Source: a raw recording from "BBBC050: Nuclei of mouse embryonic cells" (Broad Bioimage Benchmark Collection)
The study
The collection holds 3D fluorescence time-lapses of 15 live early mouse embryos, imaged from the fertilized egg onward and published as a benchmark for nucleus segmentation. Eleven carry histone H2B-mRFP1 (IX71 microscope) and four H2B-mCherry (CV1000); "train" and "test" name these two sets, not treatments.

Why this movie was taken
It is one H2B-mRFP1 embryo of the set, with no recorded treatment or stimulus. Grey is H2B-mRFP1, which marks chromatin, including that of any polar bodies; cell outlines are not labelled. 20x oil lens. Each frame is a maximum projection of 51 planes 1.75 µm apart, so nuclei at different depths can overlap. Field 107 x 106 µm, 0.2 µm per pixel (0.8 µm raw, enlarged 4x). There are 11 frames, 8 h 20 min apart, from 0 to 83 h 20 min after imaging began, with times inferred from file names and the stated 10 min interval. Time since fertilization is unknown. Only every 50th stack is archived, so whole divisions and movements can fall between frames and single nuclei cannot be tracked reliably. Light smoothing, fixed contrast with gamma 0.55 (brightest spots clip), no registration or bleaching correction.

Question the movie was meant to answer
None specific to this embryo; as benchmark material, how do the number, size, shape, brightness and arrangement of the labelled nuclei compare from frame to frame?

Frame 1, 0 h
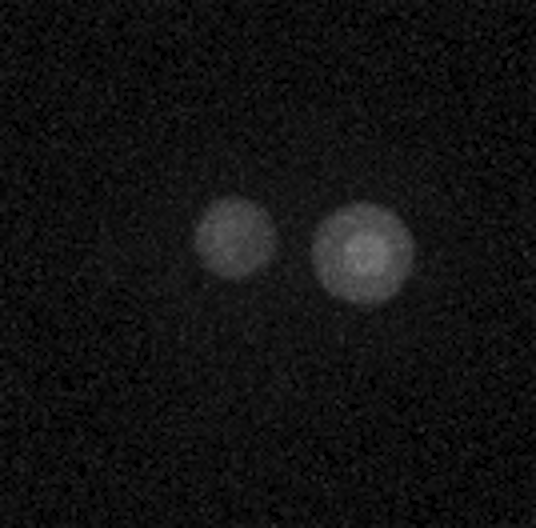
This is an early mouse embryo, most likely still a one-cell zygote. After fertilization, the sperm and egg genomes are packaged in separate pronuclei, which swell, replicate their DNA and move toward the cell centre. Their envelopes then break down and the chromosomes join the first mitotic spindle. Cleavage follows without overall growth, so cells and nuclei generally become smaller before compaction and blastocyst formation. H2B-mRFP1 is built into nucleosomes, so it reports chromatin amount and packing but not cell borders. With no treatment, the series samples normal development: how nuclear number, size and arrangement change over about 83 h.

The embryo now holds two separate, round, smooth-edged interphase nuclei, about 16 and 20 µm across and 25 µm apart centre to centre. Their large, unequal sizes and diffuse, dim H2B fit decondensed pronuclei, with the larger probably paternal, as is usual in mouse; the label cannot prove parentage, and without membranes a two-cell embryo is not strictly excluded. No condensed chromosomes are visible, so neither is in mitosis. The larger one has a brighter core about 9 µm across, probably chromatin gathered around a nucleolar precursor body. A polar body projected onto it is unlikely, because three other embryos of this set show the same core in their larger pronucleus, with a separate, much fainter polar-body-like patch outside.

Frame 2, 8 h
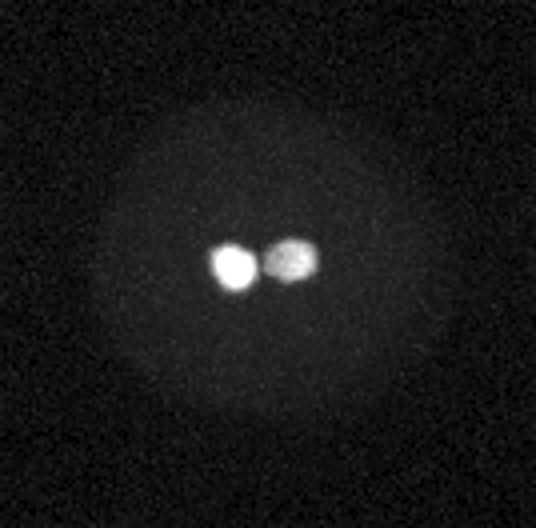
The zygote is probably in its first mitosis: the two large, dim pronuclei are gone, and the embryo now holds two compact, bright H2B masses, each about 8 to 10 µm across and nearly touching near its centre. Condensation packs chromatin into a smaller volume, raising local H2B signal. The even haze, now filling a single rounded area about 64 by 72 µm, fits a cell not yet cleaved, with soluble H2B released as the envelopes broke down; ongoing H2B-mRFP1 synthesis could also brighten both haze and chromatin.

The masses are most likely sister chromosome sets in late anaphase or telophase. They are small, smooth and similar in size, whereas a zygote of this set caught earlier in mitosis shows one 18 by 24 µm cluster of resolved chromosomes. Their unequal brightness does not argue against sisters: a clear anaphase pair in another embryo of the set differs about twofold, and a spindle tilted in depth would make one set dimmer and shorten the 11 µm gap between centres. The two parental sets, still apart, remain possible. In mouse zygotes each first assembles its own spindle, though the two spindles align by metaphase and separate their chromosomes in parallel (PMC8563290). A polar body is unlikely, as these bodies are very faint in this set.

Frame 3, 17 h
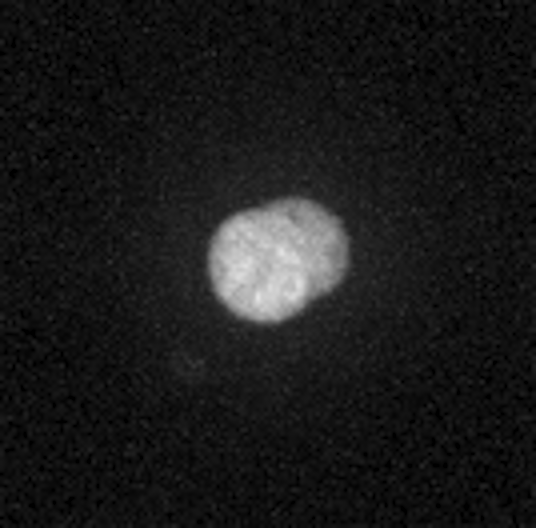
The embryo has probably completed its first cleavage and now sits in two-cell interphase. In place of the compact masses it holds two round, smooth-edged nuclei, each about 20 to 23 µm across, so their chromatin has decondensed and spread its H2B through a larger volume at lower local brightness. Yet they are roughly four times brighter than the similarly large pronuclei at 0 h, so the embryo has probably kept making H2B-mRFP1 and loading it into its nuclei; packing alone would not explain this. The nuclei overlap in projection, most likely because the two blastomeres lie at different depths, as after a division steeply tilted toward the viewing axis, although a binucleate cell cannot be excluded without membranes. The cytoplasmic haze has faded as H2B was probably imported into the re-formed nuclei. Bright flecks and a small ring in the nearer-looking nucleus may be heterochromatin around nucleolar precursor bodies. In other mouse embryos, this long second cycle includes the main wave of genome activation, which H2B cannot report.

The only other candidate is a very faint patch nearby, probably a polar body. No bright compact body persists, as expected if both 8 h masses were sister sets that each became one of these nuclei.

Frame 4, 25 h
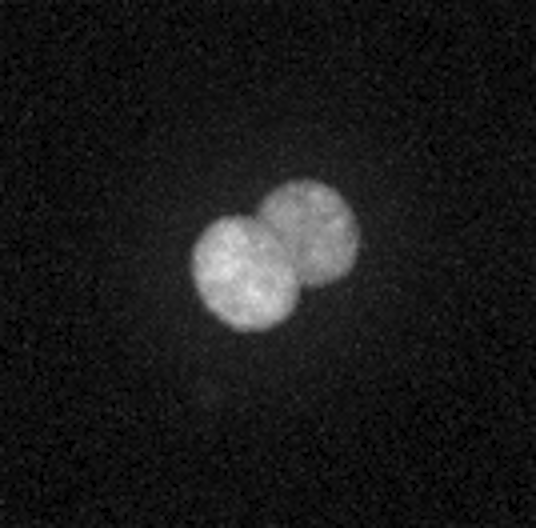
The embryo is still in two-cell interphase. It holds the same number of nuclei, both smooth-edged, decondensed and still about 20 to 23 µm across, with no compact chromosomes. A pause of at least 8 h with no net division fits the long second cycle. In other mouse embryos most of this cycle is a prolonged G2 after DNA replication, but H2B cannot distinguish S from G2 here.

The nuclei now overlap much less, their projected centres having moved from roughly 8 to 15 µm apart. The faint possible polar body has shifted too, so the embryo probably turned or settled, bringing its two blastomeres more side by side, although nuclear movement within the cells could contribute. The clearer separation supports two distinct nuclei but still does not show the cell boundary.

One nucleus remains dimmer, more likely because it lies deeper than because it has less chromatin. The small ring is no longer distinct, either because chromatin around the nucleolar precursor has reorganized or because the viewing angle has changed.

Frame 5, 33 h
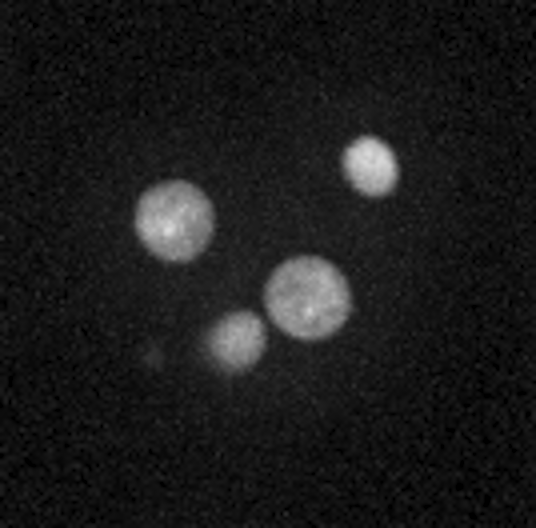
Both blastomeres have probably completed the second cleavage, taking the embryo to the four-cell stage: two nuclei have become four well-separated, smooth-edged ones. None holds compact chromosomes, so mitosis itself fell between frames, and the doubling ends the long two-cell interphase.

The nuclei form two size classes, two about 16 to 17 µm across and two about 11 to 12 µm. Nuclei swell after mitosis as they import protein and chromatin decondenses, so the smaller pair are probably sisters from the blastomere that divided later. One is also the brightest, as tighter chromatin would predict; the other is dimmer and blurred, probably because it lies deeper. Such asynchrony is common in mouse embryos, though sisterhood here is inferred.

Lines joining the similar-sized nuclei cross in projection, which would fit the crosswise, roughly tetrahedral packing common at four cells. The faint patch persists without dividing, strengthening its reading as a polar body.

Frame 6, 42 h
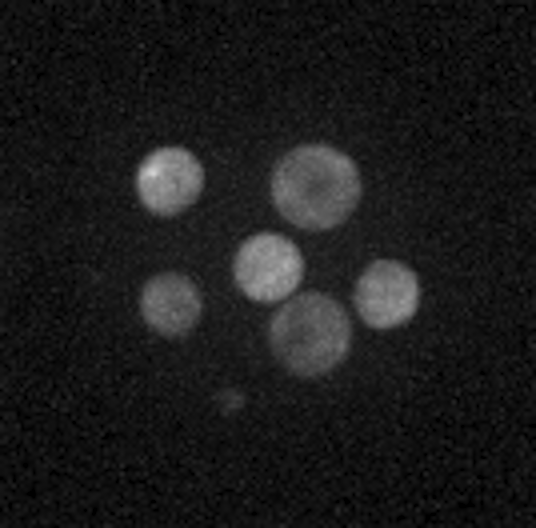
The embryo is probably partway through its third cleavage round, passing from four cells to eight. It now holds six separate interphase nuclei, as expected if two of the four blastomeres divided between frames and two have not. The four smaller nuclei, about 12 to 14 µm across, are probably the new daughters; the two of about 16 to 18 µm are probably still four-cell-stage nuclei. None contains compact chromosomes.

This split supports the asynchrony inferred at 33 h. Most simply, the earlier-dividing pair has divided first again, while the later pair has swollen from its earlier 11 to 12 µm to the present 16 to 18 µm, but the nuclei cannot be tracked to prove it. The large nuclei are dimmer, probably because swelling spreads their H2B, though depth may contribute. Their darker interiors may be nucleoli or precursor bodies excluding chromatin.

The faint patch remains single and outside the cluster, fitting a polar body; its shift suggests that the embryo turned or its cells rearranged.

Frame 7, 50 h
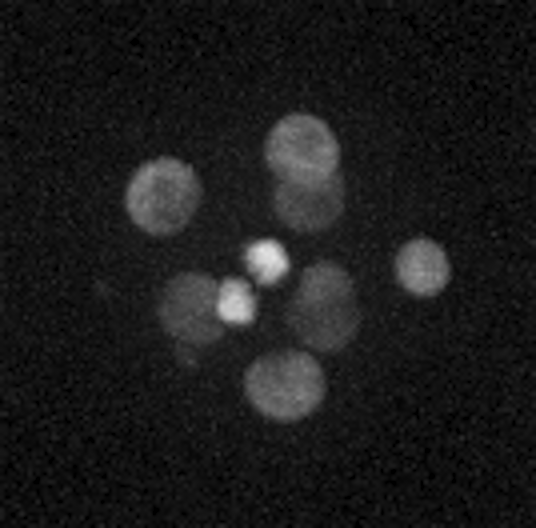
The embryo has probably completed its third cleavage and begun the fourth. I count ten chromatin bodies: six interphase nuclei about 14 to 16 µm across, two smaller ones near 11 µm, and two compact, very bright masses of 8 to 9 µm. The simplest reading is that the two cells that had lagged at 42 h divided, making eight, and that two of those eight have since split or are splitting. The small interphase nuclei would then be recent daughters, though tracking cannot prove it.

The bright masses sit about 10 µm apart, match in size and brightness, and have slightly irregular outlines, so they are most likely sister chromosome sets in late anaphase or telophase, before decondensation spreads their H2B. Two separate mitotic cells, or dying cells with shrunken chromatin, are less likely.

Dim, overlapping nuclei probably lie deeper, so the embryo is now stacked in depth. At this stage other mouse embryos compact and then begin allocating inner cells, but without membranes neither can be read here.

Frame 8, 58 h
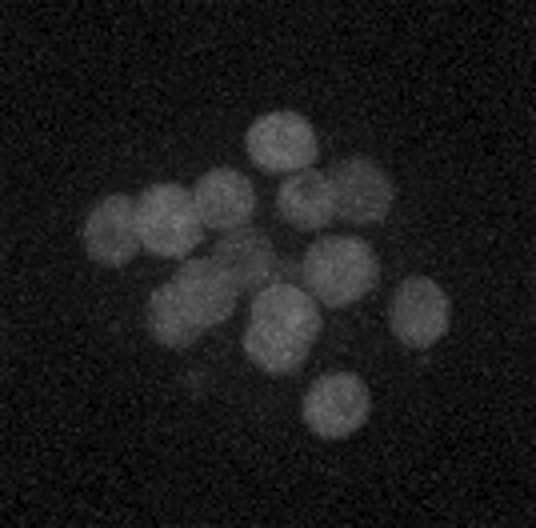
The embryo has probably nearly or fully completed its fourth cleavage round, reaching about 16 cells. I distinguish about 14 interphase nuclei, up from ten chromatin bodies, and overlap in the dim centre could hide one or two more. The compact bright masses are gone without leaving bright fragments, which supports dividing sister sets over dying cells; their chromatin has presumably decondensed in daughter nuclei.

The nuclei are now alike, about 12 to 15 µm across and similarly dim. The cells are therefore probably all well into interphase, though lost asynchrony could simply be hidden between frames. Decondensation accounts for part of the dimming, but the interphase nuclei are also dimmer than before, so H2B-mRFP1 dilution by division or bleaching probably contributes.

Several peripheral nuclei are slightly oval, with long axes along the embryo's edge, as expected if compaction is flattening outer cells. Other nuclei project centrally, where inner cells would lie, but overlying outer cells would too.

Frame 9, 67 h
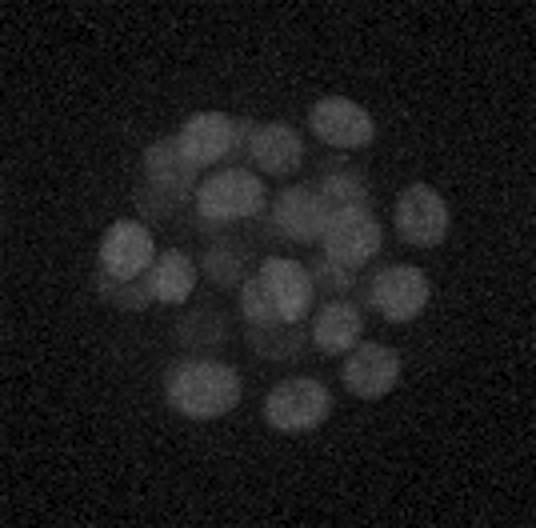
The embryo is probably well into its fifth cleavage round, passing from about 16 cells toward 32. I distinguish roughly 24 to 26 interphase nuclei, up from about 14, though overlap makes this a minimum and the round could be nearer completion. No chromatin is visibly condensed, so these divisions fell between frames.

The nuclear cluster still spans about 70 µm, so cleavage is partitioning existing volume rather than adding to it. Most nuclei are now about 10 to 13 µm across, smaller than before. They are also somewhat dimmer, fitting continued H2B-mRFP1 dilution or bleaching; the faintest probably lie deepest.

Several peripheral nuclei are now clearly oval along the embryo's edge, strengthening the case for flattened outer cells, probably future trophectoderm. Other mouse embryos begin forming a blastocoel near 32 cells, but no clear nucleus-free cavity appears here, and overlying nuclei could hide a small one. The possible polar body can no longer be distinguished.

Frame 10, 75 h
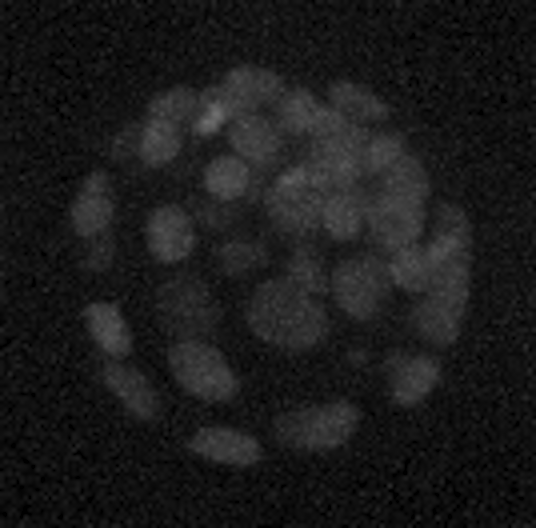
The embryo has most likely become an early blastocyst, with fluid opening a cavity inside it. The outline around its nuclei has grown from about 68 to 80 µm across. Nuclei moving out to the surface could account for part of this, but 80 µm also exceeds the 64 to 72 µm of the uncleaved cell at 8 h, so the embryo is now gaining volume. In other mouse embryos, trophectoderm Na/K-ATPase helps build an ion gradient that draws water inward, and tight junctions help hold the fluid in (PMC3617173).

Nuclei are now sparse on one side and crowded on the other, probably where the inner cell mass lies, though projection stacks outer nuclei there too. Along the sparse side, rim nuclei are thin ellipses, about 14 by 7 µm, while some central ones look broad, round and dim. That fits stretched trophectoderm nuclei seen edge-on and face-on.

I distinguish roughly 32 to 36 nuclei, up from 24 to 26, so the fifth cleavage round is probably near completion. One compact, bright, elongated body, about 7 by 4 µm, is probably a metaphase plate; a dying cell's condensed chromatin remains possible.

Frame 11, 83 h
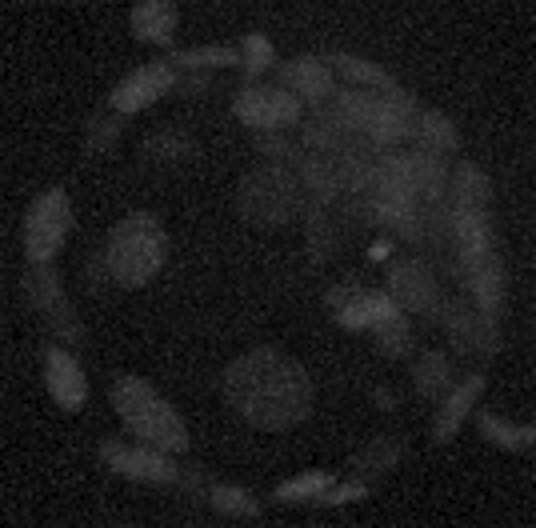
The blastocyst is expanding: the main outline around its nuclei has grown from about 80 to 97 µm across, roughly a 1.8-fold volume gain if near-spherical. A large nucleus-free region now occupies much of the interior, strengthening the cavity reading. Continued fluid entry is probably stretching the trophectoderm, whose rim nuclei form thin ellipses, one only about 5 µm thick, while a dim, round nucleus about 17 µm across is probably a flattened one seen face-on.

Nuclei remain crowded on one side, probably the inner cell mass plus overlying polar trophectoderm; depth and overlap blur them too much to count. A compact bright body there, about 4 to 5 µm across, is probably a pyknotic nucleus, as cell death is common in mouse inner cell masses, though an end-on metaphase plate or polar body is possible.

At least two nuclei now lie outside this outline, on different sides, both cut off by the edge of the field; none lay outside at 75 h. Trophectoderm may be herniating through the zona, as in hatching, but excluded cells or a neighbouring embryo cannot be ruled out.

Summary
Preimplantation cleavage divides a large egg into ever smaller cells, which then form an epithelium around a fluid-filled cavity. At 0 h the embryo probably held two pronuclei, and by 8 h two compact chromatin masses in one uncleaved cell suggested its first mitosis, most likely sister sets separating. It kept two large interphase nuclei at 17 and 25 h, fitting a long two-cell cycle. It then held four nuclei at 33 h, six at 42 h, ten chromatin bodies at 50 h, about 14 nuclei at 58 h and 24 to 26 at 67 h. The nuclear cluster widened from about 50 µm at 33 h to about 70 µm at 58 and 67 h, but only to the size of the uncleaved cell (64 to 72 µm at 8 h), so division mostly partitioned existing volume. By 75 h it had about 32 to 36 nuclei and had widened to 80 µm; at 83 h it reached 97 µm around a large nucleus-free space. Fluid entry probably stretched the trophectoderm, flattening its rim nuclei, while the crowded side probably held the inner cell mass. H2B shows chromatin only, so cell borders, lineage and pumping are inferred.

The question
The movie answers it partly. Number is clear from 17 to 42 h, approximate from 50 to 75 h, and unreadable at 83 h, where nuclei overlap. Interphase nuclei shrank from 20 to 23 µm (17 and 25 h) to about 10 to 13 µm (67 h), but also swelled within cycles, as the two size classes at 33 and 42 h suggest. Shape went from round to oval at the rim (58 and 67 h), then thin ellipses (75 and 83 h). H2B signal rose about fourfold between the pronuclei at 0 h and similarly large nuclei at 17 and 25 h, so packing alone does not explain the rise; the later fall confounds packing, dilution, depth and bleaching. Arrangement changed from a cluster to a shell with one crowded side.

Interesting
1. Division asynchrony: two nuclear size classes at 33 h were followed by six nuclei at 42 h. One two-cell blastomere's descendants may run ahead; another embryo of the set held three nuclei at 33 h. Asynchrony is fairly certain, the lineage link is not. Imaging every 10 min with lineage tracking would test it, and whether early dividers contribute more inner cells.

2. A large, dim nucleus, about 17 µm across, beside the cavity at 83 h, with a similar one of about 16 µm at 75 h. It is probably a flattened mural trophectoderm nucleus seen face-on, but extra DNA, from early endoreduplication or failed division, is possible. Confidence is moderate. Measuring its thickness in the 3D stack and its DNA content, with CDX2 staining, would separate these.

3. Nuclei outside the main outline at 83 h, where none lay at 75 h. They could be trophectoderm herniating through the zona, excluded cells or a neighbouring embryo. Confidence in hatching is low, since both are cut off by the edge of the field. Brightfield views of the zona, a membrane label and a wider field would decide.

